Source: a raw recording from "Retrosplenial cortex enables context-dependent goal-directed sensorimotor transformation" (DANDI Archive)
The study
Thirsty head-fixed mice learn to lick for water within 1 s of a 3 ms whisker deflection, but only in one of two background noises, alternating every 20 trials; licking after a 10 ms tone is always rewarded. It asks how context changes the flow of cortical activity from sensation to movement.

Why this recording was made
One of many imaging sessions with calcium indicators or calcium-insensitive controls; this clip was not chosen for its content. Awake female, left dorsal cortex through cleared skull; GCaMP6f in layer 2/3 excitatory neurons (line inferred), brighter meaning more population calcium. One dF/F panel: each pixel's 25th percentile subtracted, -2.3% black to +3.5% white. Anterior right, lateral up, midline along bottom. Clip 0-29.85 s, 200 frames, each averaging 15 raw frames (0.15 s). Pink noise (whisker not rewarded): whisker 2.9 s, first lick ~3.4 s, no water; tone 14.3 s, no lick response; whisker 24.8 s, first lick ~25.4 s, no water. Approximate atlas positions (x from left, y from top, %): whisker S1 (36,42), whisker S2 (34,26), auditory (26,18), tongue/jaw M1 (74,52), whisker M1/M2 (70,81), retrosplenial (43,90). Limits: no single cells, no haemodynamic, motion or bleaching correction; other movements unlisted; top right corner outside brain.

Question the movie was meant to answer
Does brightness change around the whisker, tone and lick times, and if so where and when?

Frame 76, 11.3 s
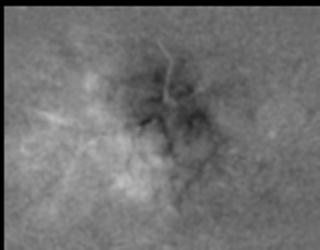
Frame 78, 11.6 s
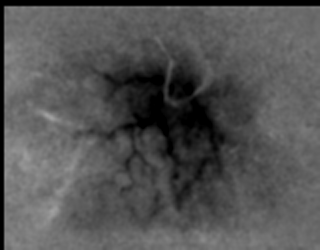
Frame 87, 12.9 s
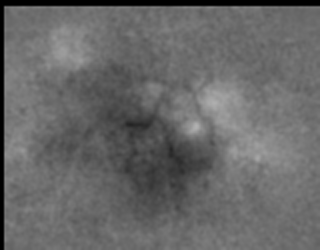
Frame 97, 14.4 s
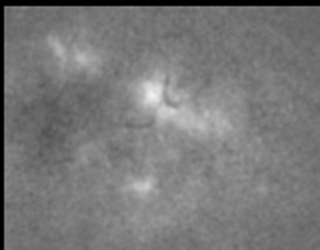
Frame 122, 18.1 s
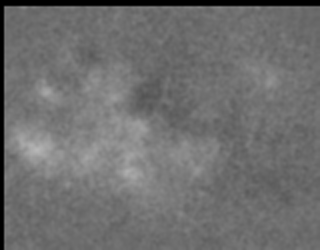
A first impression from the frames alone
A recurring set of sites surrounds whisker S1 while its centre stays comparatively dim. Frames: at 8.4 s compact foci appear near S2, medial to whisker S1 and posteriorly. At 20.3-20.4 s an oblique bar near S2 and a V-shaped medial arc enclose dimmer whisker S1, with posterior activity. At 26.3-26.6 s border and medial foci coexist again, though the medial focus lies somewhat closer to the midline. Notes: sites appear together within one 0.15 s frame at 20.1 s. Inference: a linked network of body-map, S2 and association areas, perhaps including zones bordering the barrel field, driven by posture or shared thalamic input.

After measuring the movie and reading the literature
Two touch-cortex patches sometimes flash together
In an awake mouse, two patches of cortex on either side of the whisker touch area, one probably for the body and one at or beside the second touch area, lit up together a few times in 30 seconds while a point between them rose less, probably a familiar pairing of linked touch areas, not a special ring.

What is missing comes first. No body video, body-stimulation map or histology is available, so the identity of the sites and the cause of their activity are untested. A random-seed control for the seed maps was not run because the call budget was spent.

The reader described bright sites around a dimmer whisker S1 at 8.4, 20.3 and 26.3 s. Two of the three events share sites: lateral and medial foci fall within 2 px of each other, 12 s apart. At 20.1 s the lateral and medial sites rise by more than 2% in one frame while the atlas whisker point rises 0.4%. The third event, after a lick, has displaced foci and matches only at the level of the null maxima. The posterior site does not covary with the lateral one.

The boldest claim kept is that the lateral and medial sites are jointly active more often than time-shifting predicts in 3 of 5 GCaMP movies, from 2 of 3 mice. In this movie that is 8 frames in 4 episodes, against 1.3 frames. It is absent in RD043 and in one of two RD055 movies. A medial seed gives a lateral correlation maximum in 5 of 5 GCaMP movies (r=0.45-0.77) against 0.34 in one GFP control, but the search window favoured finding one. Correlation at fixed points in GFP (0.23) equals that in the weakest GCaMP movie (0.22), so part of the weak coupling may be blood or motion. The strong one-frame events here are unlike that.

The dim centre does not generalise: elsewhere the atlas point often correlates better with its lateral neighbour than the medial site does. The atlas point may also miss the barrel column of the stimulated whisker, whose spot appeared about 1 mm anterior in one of two deflections. That spot was bright 0.45 s before the 20 s event, so vessels do not hide it. All whiskers but C2 were trimmed.

The likeliest reading, about 60%, is linked S1 and S2 maps flanking the barrel field. By position the medial site is probably trunk or limb S1; the lateral site lies at or near the whisker-evoked secondary peak, so S2 is likely but its body part is not shown. PMC6972923 maps such a mirrored body representation in S2. A dysgranular surround remains possible at 8-10%.

Averaging 15 raw frames hides short lags; it cannot create the sites. The source paper plots pre-stimulus seed maps that may contain the pairing. Spontaneous motifs of this kind are known (PMC5328594). What is new is only a few clear single episodes.

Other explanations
1. Dysgranular cortex around the barrels recruited as a surround, about 10%. For: bar and arc flank the barrel region; this zone gets deep-muscle and joint input (PMC9243138). Against: discrete patches, posterior site uncoupled, medial domain wide in seed maps. No histology, so not excluded.
2. Chance grouping among many changing patterns, about 12%. For: few episodes; loss of four drops r to 0.36; none in RD043 or one RD055 movie. Against: shift nulls in 3 of 5 movies.
3. Shared blood or motion signal, about 8% for the coupling in general, lower for f57 and f135-137. For: GFP L-M r=0.23; some joint frames in other movies lie near dark dips or motion. Against: one-frame rise here, no vessel pattern in a check, weaker GFP local contrast (95th percentile 0.56 vs 1.23).
4. Low gain or vessel masking at C, about 5% as the whole cause of the dim centre. For: C has the lowest residual SD here (0.22 vs 0.31-0.46). Against: C is not the quietest in RD043 or RD055 (0.30-0.46), and W reached 3.2% three frames before f135.
5. Active inhibition of whisker S1, about 5%. W fell 1.33 to 0.63 over f134-136 but was already falling; negative W correlations are biased by mean subtraction.
All whiskers except C2 were trimmed (paper Methods), an ordinary reason for a quiet barrel field.

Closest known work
Nearest, PMC6972923 (passages opened): voltage-dye map of mouse S2 with whiskers, trunk, tail and paws, lateral to and mirroring S1. Same: body parts represented in S1 have lateral S2 partners. Differs: evoked, anaesthetised.
PMC5328594 (passages opened): spontaneous mesoscale motifs in awake and anaesthetised mice, matched to seed maps and attributed largely to intracortical projections. Same kind of recurring coactive sites. Differs: passages read do not single out this pair or a dim barrel centre.
PMC6814845 (passages opened): spontaneous functional connectivity among limb, whisker, S2 and association areas; anaesthetised, nerve injury.
PMC8795561 (passages opened): spontaneous mouse somatosensory network by fMRI, S2 driven mostly by direct S1 input; slow signal, anaesthetised.
PMC9243138 (passages opened): dysgranular versus barrel field; supports rival 1.
PMC12436497: search result only, not read.
Left as new: only single episodes in awake task mice with this pairing, in a handful of clips; no new principle.

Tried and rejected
A pooled peak-density map was dominated by frame-border peaks and is not used. A ring including the posterior site: rejected (L-P r=0.01). A strict three-event repeat: rejected. A dim centre as a general rule: not supported; L-C correlation exceeds L-M in RD041's second movie (0.29 vs 0.22), RD043 (0.64 vs 0.27) and one RD055 movie (0.48 vs 0.40), though C is near L; C is up in 2 of 5 joint frames in RD041's second movie, W in 2 of 8 in RD055. With the second medial point m as seed, lateral r is 0.71, 0.37, 0.67, 0.48 and only 0.27 in GCaMP, 0.19 in GFP.
Not run, call budget spent: random-seed null for the lateral maximum, saddle-depth test of its compactness, shifted-template null in other movies.
PROCESSING: a fixed per-pixel baseline cannot create a one-frame rise; 15-frame averaging hides any lag under 0.15 s and can make a sequence look simultaneous; clipping at 3.5% understates M; the 30 s excerpt limits episode counts; mean subtraction biases distant sites to negative r.

